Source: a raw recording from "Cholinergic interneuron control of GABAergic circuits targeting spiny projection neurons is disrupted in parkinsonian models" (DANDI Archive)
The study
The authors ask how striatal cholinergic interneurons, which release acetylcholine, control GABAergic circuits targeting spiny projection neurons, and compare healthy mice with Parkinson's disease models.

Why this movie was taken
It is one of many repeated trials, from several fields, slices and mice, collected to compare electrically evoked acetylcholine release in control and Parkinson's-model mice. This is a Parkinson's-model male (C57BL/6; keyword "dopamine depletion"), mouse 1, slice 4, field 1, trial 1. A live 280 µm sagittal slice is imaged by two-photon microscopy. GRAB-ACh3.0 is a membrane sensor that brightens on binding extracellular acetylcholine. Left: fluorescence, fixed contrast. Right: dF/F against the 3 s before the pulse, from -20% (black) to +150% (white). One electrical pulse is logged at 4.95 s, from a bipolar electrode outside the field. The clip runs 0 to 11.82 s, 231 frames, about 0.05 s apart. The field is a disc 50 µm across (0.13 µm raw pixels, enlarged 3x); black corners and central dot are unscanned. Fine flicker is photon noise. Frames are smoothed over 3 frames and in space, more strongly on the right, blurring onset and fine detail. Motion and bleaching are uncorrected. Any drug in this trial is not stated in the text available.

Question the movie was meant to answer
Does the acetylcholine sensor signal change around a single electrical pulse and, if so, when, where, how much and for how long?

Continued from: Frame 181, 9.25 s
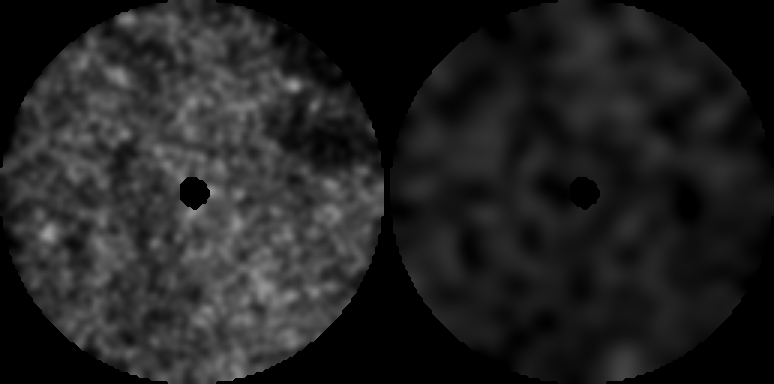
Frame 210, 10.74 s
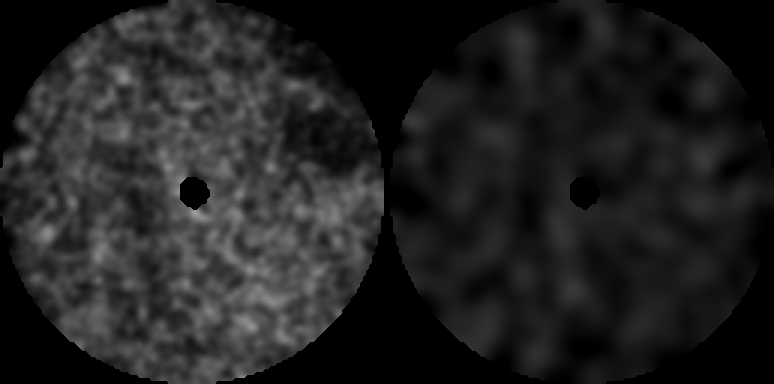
The striatal neuropil stays at about its resting acetylcholine level up to 5.79 s after the pulse. GRAB-ACh3.0 averages about 3% below zero, and no synchronous release from the cholinergic axons stands out. The deficit has deepened by less than one point since the previous interval, a slow slide expected of bleaching; a small loss of tonic acetylcholine added to it could not be told apart.

The rim patch at 9.25 s is gone by 9.51 s. A curved streak between the centre and rim at 9.97 s resembles a short length of axon, but no matching process appears in raw fluorescence and it is absent by 10.23 s, so noise shaped by smoothing is likelier than release along one fibre.

A return to rest does not show that the axons have recovered their full capacity to release. Vesicle refilling or lingering autoreceptor inhibition could still limit them, and only a second pulse would test that.

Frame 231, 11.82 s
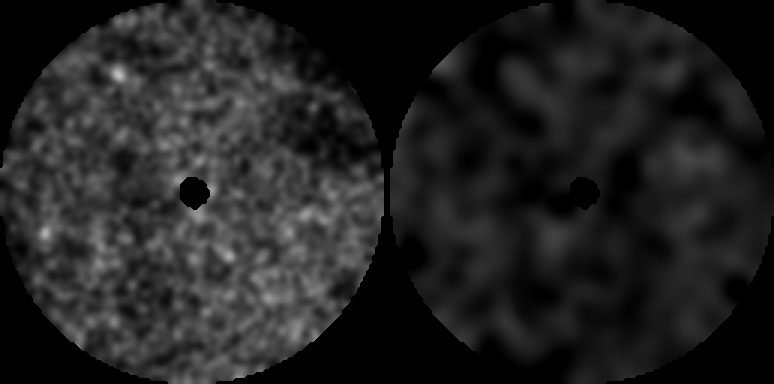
The striatal neuropil ends the record at about its resting acetylcholine level, 6.87 s after the pulse. GRAB-ACh3.0 averages about 3% below zero, with no second synchronous release and no further deepening. A patch between the centre and the rim at 11.10 s reaches about 22% and is gone by 11.31 s, no slower than smoothed noise, so noise is likelier than a small local release. The stronger mottling at 11.82 s probably comes from the last frame having fewer neighbours to average, rather than from busier axons.

Across the trial, one pulse raised acetylcholine almost throughout the patch, taking the sensor to about 75% dF/F on average within 0.1 s. The signal halved by 0.23 s, was down to about 4% by 0.8 s and reached baseline by about 1.2 s. Near-simultaneous release from many cholinergic varicosities, followed by acetylcholinesterase clearance and sensor unbinding, accounts for this. Whether dopamine loss changed its size or duration needs control slices and repeated trials.

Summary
Cholinergic interneuron axons branch densely through striatal neuropil and release acetylcholine, which acetylcholinesterase rapidly hydrolyses. GRAB-ACh3.0 reports the extracellular transmitter as it binds sensor on nearby membranes. From 0 to 4.83 s the neuropil rested, with only scattered fluctuations that behave like photon noise and a slow loss of fluorescence of about 1% per second, probably bleaching; steady tonic release would be hidden in the baseline. Around the 4.95 s pulse, acetylcholine rose across nearly the whole patch. The sensor signal climbed from 4.88 s (early because of frame averaging), peaked at about 85% dF/F in the centre at 4.98 s and about 75% over the field at 5.04 s. The centre-to-rim lag probably reflects scan timing, since control and model recordings from other mice share it. Calcium-triggered release from many varicosities, driven by the pulse, is the likely source. The signal halved by 5.18 s, was down to about 4% by 5.76 s and reached baseline by about 6.17 s, presumably through enzymatic clearance and sensor unbinding. No second synchronous release or clear undershoot appeared through 11.82 s; the final level, about 3% below zero, fits slow bleaching.

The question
Yes: acetylcholine sensor signal rises around the single pulse. The movie answers this clearly for the broad time course, and partly for exact onset and fine location. The rise is evident at 4.93 s, averages about 75% dF/F at its 5.04 s peak almost throughout the neuropil, halves 0.23 s after the pulse, and nears baseline by 0.8 s, with a tail of a few percent to about 1.2 s. The sensor-poor pocket shows no reliable rise. Smoothing blurs onset. Peaks in two control recordings (about 35% and 83%) overlap those in three other recordings and trials from model mice including this one (about 48%, 53% and 76%), as do the decay times, so this small sample cannot show whether the Parkinson's model alters release; the drug condition is also unstated.

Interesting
1. *Rapid clearance with a small tail.* Most of the decay has a time constant near 0.2 s, suggesting functional acetylcholinesterase; in other striatal slices, an inhibitor of the enzyme prolonged this sensor's response (PMC13449880). I am confident the decay is fast, moderately so about the enzyme. A few percent fades more slowly, clearly so in only some recordings. Adding an acetylcholinesterase inhibitor would test the enzyme here; brief acetylcholine puffs would help measure the sensor's own off-rate.

2. *Broad but uneven response.* Acetylcholine may come from many closely spaced sites whose transmitter overlaps. I am fairly confident release was widespread. The pattern of stronger and weaker response persists from the peak into the decay in frames that share no photons, with a rim sector leading throughout, so the unevenness is not all noise. Uneven release and uneven sensor or background light could both cause it. I cannot tell directly stimulated axons from recruited ones. Averaged trials, and saturating acetylcholine to map sensor, could separate these; tetrodotoxin would test spike dependence, and glutamate or nicotinic receptor blockers would test recruitment.

3. *No visible pause or rebound.* Dopamine loss might weaken a pause, which was absent in L-DOPA-treated parkinsonian mice (PMC12187130), but low tonic occupancy of the sensor could hide one, and bleaching masks small late changes. Confidence is low. Recording interneuron firing during imaging, in control and model slices with and without D2 antagonists, would test this; a muscarinic antagonist such as scopolamine, expected to block this muscarinic-receptor-based sensor, would reveal tonic signal.

